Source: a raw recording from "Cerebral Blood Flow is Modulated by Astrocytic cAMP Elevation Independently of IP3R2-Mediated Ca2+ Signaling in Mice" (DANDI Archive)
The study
The authors express bPAC, a bacterial enzyme that makes cAMP under blue light, in mouse cortical astrocytes by AAV. They ask whether raised astrocyte cAMP changes vessel diameter, and whether calcium release through IP3R2 is needed. Control mice and IP3R2 knockouts are compared.

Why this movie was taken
It is one of many recordings of surface vessels before and after blue light, in bPAC and control mice. This is a 12-week male bPAC mouse under ketamine-xylazine; the file lists an Itpr2 mutant strain, but the caption does not say knockout, so IP3R2 status is unsure. Somatosensory cortex is seen from above by one-photon macroscope. Albumin-mScarlet labels plasma, so vessels are bright. Left: fluorescence. Right: smoothed change from the first 18 s (grey none, white brighter, black dimmer, ±5%). Bright lines along both walls mean widening, dark lines narrowing, one of each movement. Blue light: 18.9 to 19.9 s; its leak can dim vessels then. 150 frames, 0.8 s apart, each averaging 4 raw frames; excerpt of a longer recording. Sideways shifts and broad brightness changes were corrected; bleaching may still brighten vessels evenly. Scale not recorded.

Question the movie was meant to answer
Does vessel width change after the light pulse, and if so in which direction, where and when?

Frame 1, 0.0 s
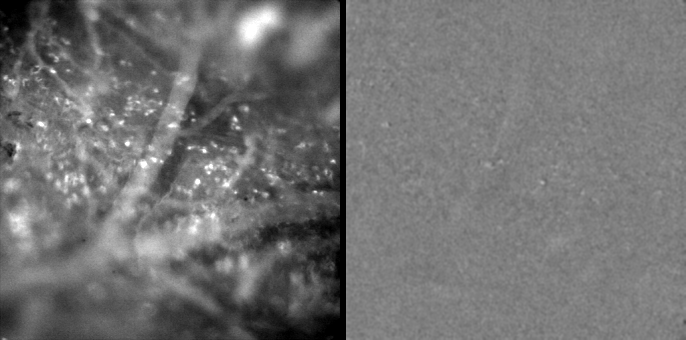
Surface vessels of the somatosensory cortex carry blood through the pia, their plasma filled with albumin-mScarlet. A wide trunk crosses the field and meets another broad vessel, with thinner branches alongside. Its calibre and confluence suggest a vein, but one still image cannot separate veins from arteries. The small bright bodies scattered between vessels are possibly macrophages or other cells that have taken up labelled albumin.

Arterial width is set by smooth muscle tone, and pericytes contribute in smaller vessels; veins, with little muscle, mostly follow pressure and flow passively. Astrocytes, unlabelled here, wrap vessels below the surface with endfeet and can release vasoactive signals such as prostaglandins, potassium and adenosine. Blue light will make bPAC raise cAMP inside these astrocytes, testing whether that alone shifts vessel tone. IP3R2 is the main calcium-release channel of astrocyte stores, so its loss would test whether calcium is needed, but this mouse's status is uncertain.

For now the vessels are at rest, with tone under ketamine-xylazine, before any light. The change map is almost uniformly grey, with no paired wall lines; a faint pale trace by the trunk and isolated specks are within baseline fluctuation. Vessel width therefore sits near its reference value.

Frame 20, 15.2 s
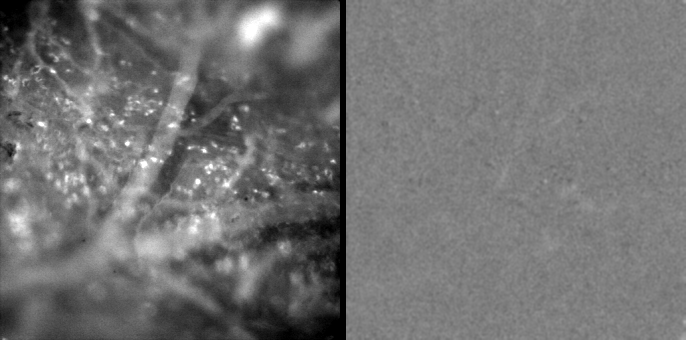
The vessels keep their average resting width through this unstimulated stretch, but their tone or filling is not perfectly steady. At 0.8 s the trunk is briefly about 2% wider: plasma reaches past both walls, and the side branch and one margin of the broad vessel brighten with it. This is gone by 3.2 s, and by 4.8 s the trunk is about 1% narrower than its mean. Later traces are fainter, slightly pale at 10.4 and 15.2 s and slightly dark at 12.8 s. No vessel develops a lasting pair of wall lines.

The paired lines at 0.8 s are not a sideways shift, which would darken one wall. They suggest weak spontaneous vasomotion, which in other cortical recordings centres on 0.1 Hz (PMC12285523), or a passing pressure change. Several of the later traces lie on one wall and fit small brain movement equally well.

The astrocytes have not yet received the blue pulse, so bPAC should be making little cAMP. These fluctuations therefore define what the connected vessels can do unaided: about 1% below to 2% above the mean, for a few seconds. A later response must be larger than this and persist.

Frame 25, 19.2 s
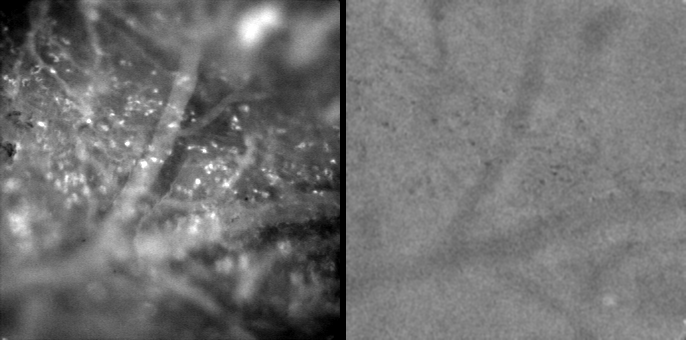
The astrocytes are now receiving the blue pulse. bPAC is probably beginning to convert ATP to cAMP inside them, but neither the cAMP nor any calcium release is visible here. Until 18.4 s the vessels keep their resting width, with only weak, one-sided traces.

At 19.2 s the trunk, the broad vessel it joins and several branches dim together within one 0.8 s step. This is probably not constriction: the darkening fills the lumens instead of tracing both walls, and the out-of-focus bright patch beyond the trunk dims too. Blue light leaking into the image explains it best, as it lowers the relative brightness of plasma without any loss of blood. A real response would also have to pass from cAMP through astrocyte signals to smooth muscle, probably too slowly to appear everywhere at once.

Vessel width therefore cannot be judged during the pulse; wall lines that persist once the light is off would be the evidence.

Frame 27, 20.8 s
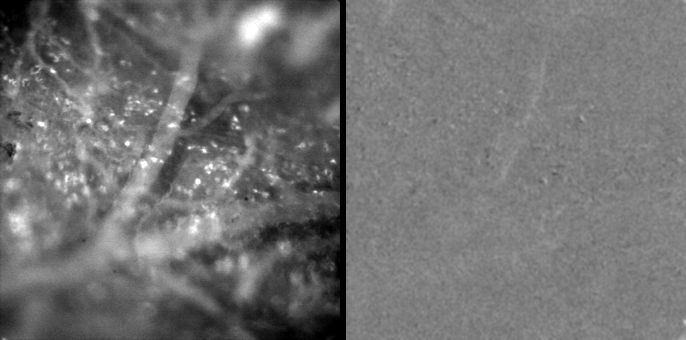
The vessels return to near their resting state as soon as the pulse ends: the lumen-wide dimming of trunk, confluence and branches is essentially gone by 20.0 s. Constricted smooth muscle would be unlikely to relax everywhere within one 0.8 s step, so this supports the earlier reading of light leak.

At 20.8 s a thin pale line runs along one wall of the trunk, on the side facing the dark strip of tissue beside it. The opposite wall dims slightly, and the trunk is less than 1% wider than its mean, inside the range it covered before the light. This is the pattern of a small sideways movement, so it is not evidence that dilation has begun.

The astrocytes probably still carry raised cAMP, because in neurons the cAMP-gated current after a brief light pulse to bPAC fell with a half-time of about 10 s (PMC8522238). Any signal to the vessel wall may therefore still be building; a line that strengthens, lasts and gains a partner would indicate dilation.

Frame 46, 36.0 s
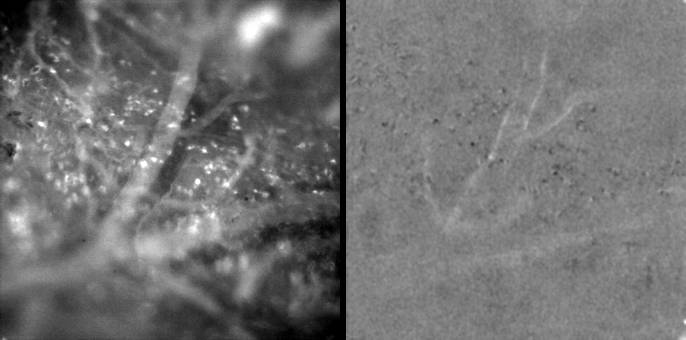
The trunk is now widening: its two walls carry pale lines along the upper stretch, meaning plasma occupies space outside the resting lumen on both sides. Its width is about 4% above rest, roughly twice the largest excursion before the light. A sideways shift would pair a pale wall with a dark one, and defocus would blur the walls, which stay as sharp as at rest.

The response starts late and then rises quickly. The trunk stays within its resting range until 28.0 s, one wall shows at 28.8 s, and both walls move outward from 29.6 to 30.4 s and remain there to 36.0 s. The side branch brightens with it, and the broad vessel gains plasma along both margins beyond the confluence, though faintly. The connected vessels thus probably widen together. A short winding vessel beside the broad vessel brightens at 23.2 to 24.8 s, before the trunk moves, so local fluctuations also continue.

This roughly 10 s lag suits astrocyte cAMP acting through released signals that relax arterial muscle. If the trunk is a vein, it may be distending passively with increased inflow. Spontaneous vasomotion or a pressure change remains possible, and strong enough blue light alone dilates surface arterioles in mice without any opsin (PMC5290324). IP3R2 dependence cannot be judged here.

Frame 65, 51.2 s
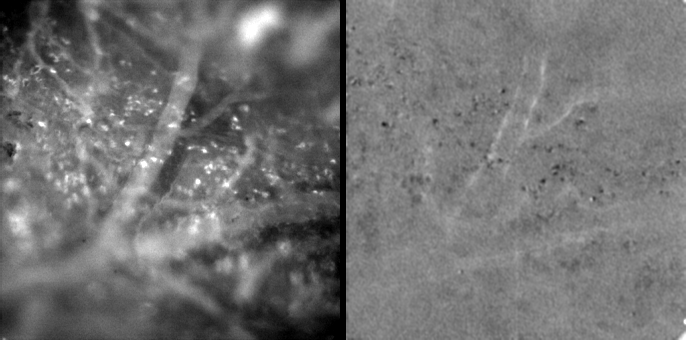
The trunk stays wider than at rest, but its width pulses and is not a flat plateau. It reaches almost 6% above rest at 40.8 s, falls below 4% by 45.6 s, exceeds 5% again at 47.2 s and dips once more at 50.4 s. Both walls stay outside the resting lumen throughout. The wall away from the branch is relatively stronger at 40.8 and 43.2 s and the branch-side wall at 46.4 and 48.8 s, so a small sideways movement probably rides on the dilation. The side branch keeps its pale trace, and by 48.8 s the branch-side line also reaches below the branch point, though faintly.

The raised average has now outlasted a typical 10 s vasomotion cycle, so a single such cycle cannot explain it. It suits astrocyte cAMP outlasting the 1 s pulse and keeping arterial muscle partly relaxed while its rhythm continues, or a vein passively following inflow.

The broad vessel's clearer line peaks at 40.8 s, and beyond the confluence its two margins both carry extra plasma, so it probably widens slightly as well. The bright cells dim steadily without changing size, which fits bleaching. Defocus is unlikely to explain the wall lines, because the trunk's walls stay sharp.

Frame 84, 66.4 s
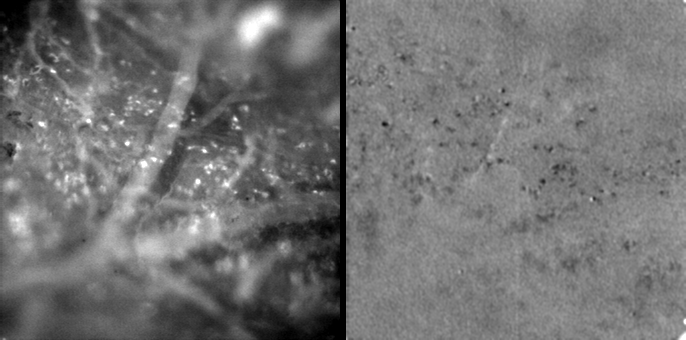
The trunk relaxes only part of the way: after widening to more than 5% it narrows sharply but keeps about 3% of extra width. Plasma lies outside the resting lumen along both walls at 51.2 and 53.6 s, weakens at 56.0 s and returns strongly at 59.2 to 60.0 s. By 61.6 s the width has almost halved. It then stays near 3% to 66.4 s, above its resting range, although only the line on the wall away from the branch remains easy to see. The side branch weakens with the trunk, and the broad vessel's line peaks at 59.2 to 60.0 s and then fades.

The timing shared by trunk, branch and broad vessel suggests that tone or pressure falls and rises across one connected set of vessels. Falling astrocyte cAMP, letting arterial muscle regain tone, would probably narrow them more gradually. So fast a drop, and the dip before it, fit vasomotion or a pressure change better. A focus shift is less likely because the walls stay equally sharp.

The bright cells stay dark after the wall lines weaken, so whatever dims them does not explain the lines.

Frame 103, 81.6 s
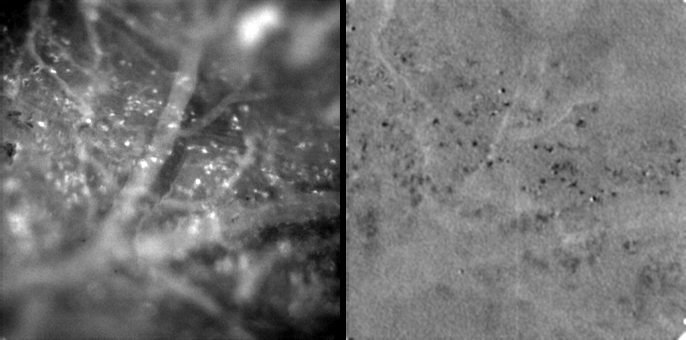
The trunk widens again and then relaxes, so the partial narrowing at 61.6 to 66.4 s was a trough and not the end of the response. Plasma spreads further past both resting walls from 68.0 s and remains there to 73.6 s, about 5% above resting width, as the side branch brightens. By 76.8 s the trunk is only about 2% wider than rest, and it recovers to between 3 and 4% by 81.6 s, with the branch following.

These repeated rises suggest slow vasomotion. The swings themselves, 2 to 3% from peak to trough, are no larger than those before the light; what differs is the raised average on which they ride, never falling below rest. Lingering astrocyte cAMP may be lowering arterial tone while its rhythm continues, but pressure changes remain possible.

A thin vessel on the trunk's far side brightens from about 72.8 s and stays bright through the trunk's trough, suggesting local filling or widening with its own timing. A short winding vessel beside the broad vessel also flashes at 68.8 to 69.6 s. Such separate events argue against one shared focus shift. The broad vessel's margins brighten with the trunk beyond the confluence, so it probably takes part in the same pulses.

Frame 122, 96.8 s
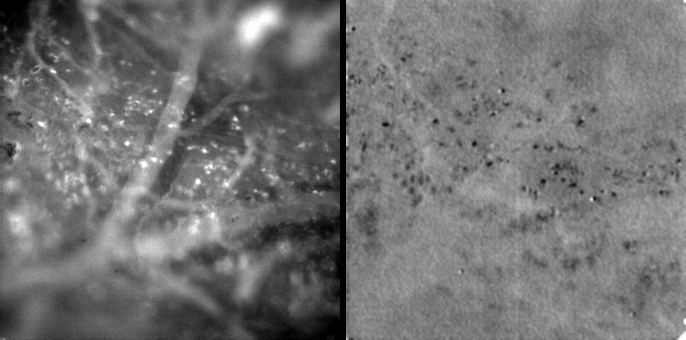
The trunk widens twice more and then returns to near its resting width. The first rise peaks at 83.2 s, with plasma past both walls and nearly 5% extra width, and subsides to about 2% by 86.4 to 88.0 s. The second reaches 5% at 89.6 to 90.4 s and is largely over by 94.4 s, leaving under 2%, at the edge of the resting range. These peaks, 6 to 7 s apart, fit vasomotion or pressure swings better than one steady relaxation. No dark wall pair appears in the troughs, so the swings still sit above rest and not around it.

The side branch rises with the trunk at 83.2 and 89.6 s and weakens with it, so the two behave as one connected system. The thin vessel on the far side does not: it is brightest at 85.6 to 88.8 s, in the trunk's trough, and rises once more at 95.2 s before fading. Such separate timing favours local changes in filling or tone over one shared focus shift. The thin vessel still holds extra plasma at 96.8 s, so its return lags that of the trunk.

Declining astrocyte cAMP could explain the trunk's return toward rest, but this movie cannot show it.

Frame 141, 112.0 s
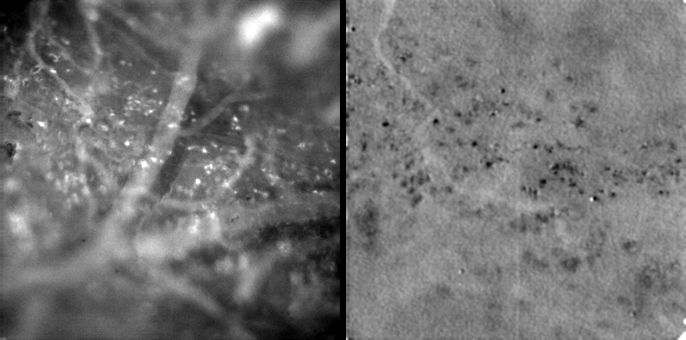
The trunk stays near its resting width, at most about 2% above it and drifting down, while the thin vessel on its far side remains active. The thin vessel never empties to its early level: it keeps part of its extra plasma signal between about 98 and 102 s, gains more at 104.0 s, weakens by 107.2 to 109.6 s, and brightens again at 112.0 s along a long, curved course. It is too narrow to separate its two walls, so widening and deeper filling look alike, but a bleaching drift would not come and go.

Peaks about 8 s apart, without matching trunk wall lines, suggest local vasomotion in smooth muscle. The signal follows one continuous winding path that crosses the lower trunk and runs on past its other side, all parts rising and falling together. The vessel therefore passes over or under the trunk and does not drain into it there. Its independent rhythm makes an arteriole likely, which would fit the trunk being a vein, although neither identity is proved.

More than 80 s after the pulse, a causal link to astrocyte cAMP is weak.

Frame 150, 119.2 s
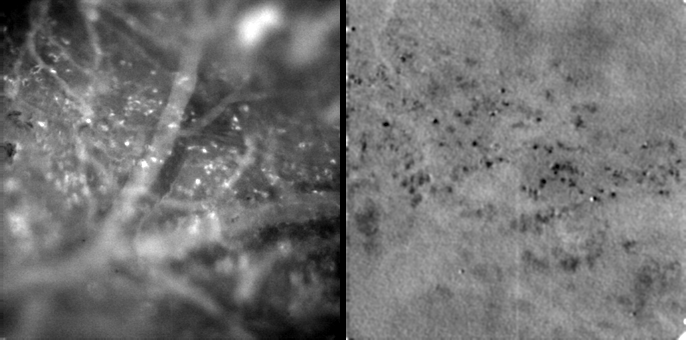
The thin vessel loses part of its extra plasma signal but does not return to its early resting state, while the trunk stays at its own. The signal drops first along the lower course and its crossing of the trunk, by 113.6 to 114.4 s. The upper stretch fades more slowly and still flickers well above its early level at 119.2 s. Smooth muscle regaining tone probably ends the local peak, although changing filling could look similar in so narrow a vessel.

The trunk shows no paired wall lines, bright or dark, and its width lies within its resting range, so its widening has ended without a rebound narrowing. Over this excerpt it began to widen about 10 s after the light, pulsed around a raised average until about 94 s, and then returned to near rest. That sequence is compatible with astrocyte cAMP temporarily lowering arterial tone, but spontaneous vasomotion remains possible. Control mice and repeated pulses would be needed to separate them, and known genotypes to test IP3R2.

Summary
Surface vessels carry albumin-mScarlet plasma. Smooth muscle sets arterial width, whereas veins mostly follow pressure. Astrocyte endfeet can release signals that alter arterial tone, and blue light should make bPAC raise cAMP in these astrocytes; neither step is visible here.

Before the light the trunk kept its average width, varying from about 1% below to 2% above it, with a brief paired widening at 0.8 s. At 19.2 s all lumens dimmed together and recovered by 20.0 s, which fits light leak better than constriction. The trunk began widening at 28.8 to 29.6 s, with plasma beyond both resting walls by 30.4 s. It stayed 3 to 6% wider until about 74 s, then swung between about 2 and 5%. The side branch filled or widened with it, and the broad vessel probably widened slightly.

The width pulsed, with peaks near 41, 47, 53, 60, 68 to 74, 83 and 90 s. The trough at 61.6 to 66.4 s still left about 3% of extra width. The trunk was near rest from 94.4 s and within its resting range at the end, without rebound narrowing. A thin vessel crossing the lower trunk filled or widened on its own schedule from about 72.8 s, was strongest near 86 to 89 s, peaked again at 95.2, 104.0 and 112.0 s, and had not returned to its early level by 119.2 s.

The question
Partly answered. The trunk widened after the pulse, chiefly along its upper stretch, by 4 to 5% on average between 30 and 60 s. Both walls moved outward and stayed as sharp as at rest, so neither sideways movement nor defocus explains it. The side branch's single trace agrees but cannot separate widening from filling. The broad vessel's two margins gained plasma with the trunk, faintly, so its widening is probable. No vessel showed a lasting dark wall pair, so I saw no constriction.

The cause remains open. The roughly 10 s lag suits astrocyte cAMP. Vessels measured in two control recordings changed by only about 1% at 30 to 60 s, while vessels in another bPAC mouse widened by about 5% or more. In a second recording of the subject of this movie, vessels drifted upward or fluctuated without a clear step. These few comparisons favour an effect of bPAC but cannot establish it: one trial with an 18 s baseline cannot exclude spontaneous vasomotion or pressure changes, and blue light alone can dilate surface arterioles (PMC5290324). IP3R2's role cannot be judged.

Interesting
1. The trunk pulsed irregularly, about every 6 to 13 s, around a raised average and without going below resting width. The swings were no larger than those before the light, so astrocyte cAMP may lower tone while ordinary vasomotion continues, or a vein may be following upstream pressure. Vasomotion is weakest in veins in awake mice (PMC12361817). Confidence is high for the raised average, moderate for the pulsing and low for the cause. Longer baselines, repeated pulses, control mice and blood pressure recording would test it.

2. The thin vessel stayed bright through the trunk's trough at 86.4 s and peaked at 104.0 and 112.0 s while the trunk was near rest. Its signal follows one winding path across the lower trunk, whereas trunk, side branch and broad vessel pulse together. It may be an arteriole with its own rhythm crossing a venous tree. Confidence is high for separate timing and the crossing, and low for identity. Two-photon diameter and flow measurements with a smooth muscle marker would help.

3. The scattered bright cells dimmed progressively, by about 14% at the end, while plasma did not. Circulation renews plasma, so trapped label may bleach in place, possibly in macrophages; the cells kept their apparent size, so defocus is unlikely. Confidence is high for dimming and low for cell identity. CD206 staining and recordings with varied excitation would test this.

